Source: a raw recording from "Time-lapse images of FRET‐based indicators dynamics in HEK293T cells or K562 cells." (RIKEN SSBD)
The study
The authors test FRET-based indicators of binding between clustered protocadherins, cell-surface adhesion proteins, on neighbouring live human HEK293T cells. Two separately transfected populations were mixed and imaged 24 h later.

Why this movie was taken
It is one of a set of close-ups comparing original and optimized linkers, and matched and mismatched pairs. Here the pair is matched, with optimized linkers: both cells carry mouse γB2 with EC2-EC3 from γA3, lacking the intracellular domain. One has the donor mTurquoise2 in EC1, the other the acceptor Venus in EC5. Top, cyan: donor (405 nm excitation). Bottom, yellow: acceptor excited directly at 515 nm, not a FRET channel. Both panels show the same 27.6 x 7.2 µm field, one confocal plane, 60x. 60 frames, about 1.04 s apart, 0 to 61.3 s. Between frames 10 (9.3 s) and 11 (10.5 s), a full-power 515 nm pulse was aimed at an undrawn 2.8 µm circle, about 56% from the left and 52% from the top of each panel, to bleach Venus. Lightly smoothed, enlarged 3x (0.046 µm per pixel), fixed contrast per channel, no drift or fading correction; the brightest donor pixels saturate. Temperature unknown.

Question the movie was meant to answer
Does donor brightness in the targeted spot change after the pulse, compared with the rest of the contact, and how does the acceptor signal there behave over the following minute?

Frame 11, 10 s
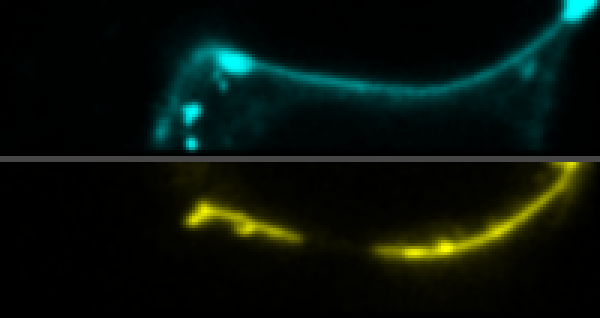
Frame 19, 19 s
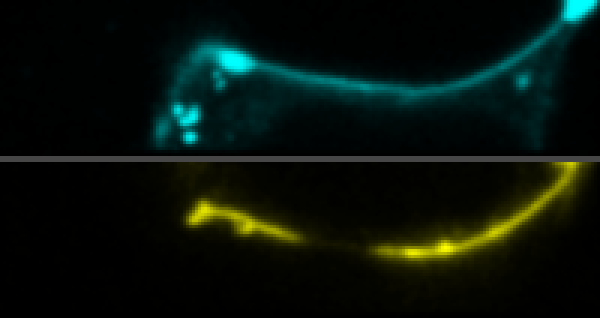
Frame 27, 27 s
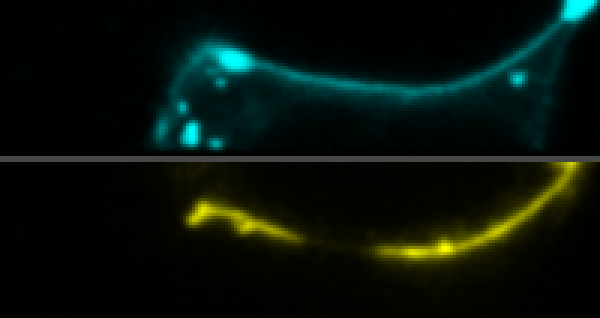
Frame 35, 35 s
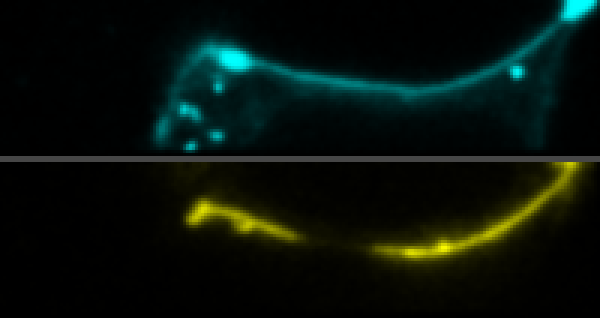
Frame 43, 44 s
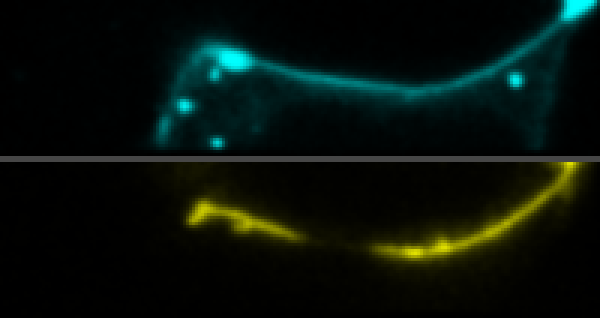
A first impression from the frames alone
Protocadherin lacking its intracellular domain stays locked at the contact for about 50 s. Frames show that the Venus gap keeps its nearly 4 µm width and sharp margins to the end, with only a faint trace inside, and the neighbouring Venus clusters keep their places. Known: freely diffusing membrane proteins would blur such edges within this time. Inference: extracellular binding (trans, probably with cis assembly) or crowding can immobilise these molecules without a cytoplasmic anchor. This applies only to the Venus side. The bright donor zone would persist even if donors exchanged, because each donor arriving there would face bleached Venus.

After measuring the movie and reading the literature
Tailless protocadherins barely move at cell contacts
After a patch of fluorescent protocadherin lacking its internal tail was bleached at a contact between two cells, little unbleached protein moved in over about 50 seconds in all six movies measured, including two with a mismatched partner, so matched binding between the cells is not shown to be what holds it.

The cause of the slow exchange described here is untested: there are no binding-dead, full-length, calcium-free or certain free-membrane controls, and the one test of matched binding that the dataset allows went against it.

What is seen is clear. In the main movie the bleached Venus gap is 3.98 µm wide just after the pulse and 3.91 µm at the end, without edge broadening beyond a slight one on the left in a second extraction. The whole profile fits best with a diffusion coefficient of 0.0004 µm²/s, and values up to 0.0045 are tolerated. The core gains about 4% of the lost signal after correction for fading, but none without it. Neighbouring clusters shift by about one raw pixel. Smoothing is too small to make such edges, and averaging would blur them.

Recovery is slow in 6 of 6 movies, 1-12% of the lost signal. Only three (main, other4, other8) have 5 µm or more of unbleached contact to supply molecules; the others are weaker tests. Exchange is not zero everywhere: other3 recovers 11.5%, the left edge of other4 broadens, and the other7 core rises from 0.16 to 0.22.

Both mismatched contacts, which the paper says show no FRET as a class, are as slow as matched ones: 7.7% and 1.0%. Only other8 combines no donor rise with a long reservoir, so the strong form of this point rests on one contact. Weak binding without FRET is possible because the constructs share γB2 EC1 and EC4-6, and contact with a like cell out of view cannot be excluded.

The tagged molecules' own intracellular domain is therefore not needed for slow exchange. Whether dense ectodomain assembly, crowding, folds or general slow movement holds them is open. Two flanks without visible donor also recover little, as the reader's refuting condition asks, but they move and may touch unlabelled cells. Temperature is unknown.

The nearest paper is the source, PMC8593154, which plots bleached-spot Venus over time for γB2 (Figure 2d caption) and does not discuss mobility. Tailless γB4 forms ordered arrays between cells; LI-cadherin is mobile at HEK293 contacts, 0.124 µm²/s; for E-cadherin the tail is the main brake. What is left as new is the diffusion limit for these tailless protocadherins and the mismatched comparison. I found no FRAP of clustered protocadherins, but searched only openly licensed text. Bleaching certain free membrane and cis-dead and trans-dead mutants would decide the cause.

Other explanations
1. Matched trans binding, with or without cis assembly, immobilises the molecules: about 25%. For: donor rise at 4 of 4 matched contacts (1.21, 1.09, 1.13, 1.33); ordered arrays of tailless γB4 between cells. Against: 2 of 2 mismatched contacts equally slow; the largest recovery (11.5%) is at a matched contact.
2. General slow movement also off the contact (crowding, cortex fences, folds, possibly low temperature): about 20% as sole cause, and it overlaps the best explanation. For: 2 flanks without visible donor recover little, other8 right -0.1% and other7 left 8%, D 0.0017±0.0011 and 0.0022±0.0009. Against: these flanks move and may touch unlabelled cells; a dim band beside the other3 contact recovers 34%, though it may be tilted membrane or an internal compartment.
3. Crosslinking or damage by the pulse: under 5%. Unbleached clusters also stay put; damage inside the spot is not tested.
4. Cis pairing with endogenous tailed protocadherins: under 5%, untested.
5. Artefact of saturation, repeated frames, drift, focus or processing: under 2% for the main movie. Short reservoir is a real limit in other3, other5 and other7.

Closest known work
Nearest: PMC8593154 (opened), the source paper: same experiment and movies; bleached-spot Venus plotted over time for γB2 per caption; mobility not discussed. Left as new: the edge and diffusion limits, and the comparison with mismatched contacts.
PMC11830823 (opened, passages): tailless γB4 forms an ordered zigzag array between HEK293 cells, full-length does not; no FRAP found in the passages searched. Static structure, different isoform.
PMC3478510 (opened, passages): LI-cadherin, short tail without known partners, recovers fully at HEK293 contacts, D = 0.124 µm²/s. Same method, opposite result; it also cites up to 90% immobile E-cadherin in mature plaques.
PMC4728362 (opened, passages): E-cadherin junction FRAP; the tail is the only single interaction that slows diffusion; non-specific trapping gives 26-31% immobile. A different cadherin, opposite emphasis.
PMC3847041 (opened, searched for FRAP/photobleaching/mobility: no match): N-cadherin cis and trans mutants.
PMC10544333 (opened, searched for FRAP: no match): γA3 cytoplasmic domain.
PMC7505656 and PMC4660814 (abstracts only): E-cadherin ectodomain cis clustering on bilayers; γ-protocadherin cytoplasmic domain in trafficking.

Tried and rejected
Matched-only immobility: not supported, 2 of 2 mismatched contacts equally slow.
Slow rise of the core as real exchange: not established in the main movie.
Measurements against the reading: other3 recovers 11.5%, its core rises from 0.139 to 0.231 corrected and 0.172 uncorrected, and up to 33% of molecules could move at the LI-cadherin rate; other4 left edge broadens, D = 0.0033±0.0007, and up to 13% could move at that rate; other7 core rises from 0.159 to 0.218 with hardly any fading (raw 0.215), up to 21%. Main 6%, other5 3%, other8 3%. These fractions ignore background.
The mismatched other8 contact edge widened briefly in frames 19-23 (0.48 to 0.77 µm) as a bright body passed, then 0.56.
Free-membrane control: not decisive; flanks move and their contacts are unknown. Apparent broadening of the other8 flank (0.53 to 0.83 µm) mostly shrank after following lateral motion (0.61 to 0.70). The other5 flanks were too poorly fitted to use; the other3 edge fit for frames 51-60 in a check failed and was replaced by a check.
Dim-pixel recovery (main 11%, other4 20%, other5 14%) exceeds the bright contact there but mixes halo, cytoplasm and membrane; not used as free membrane.

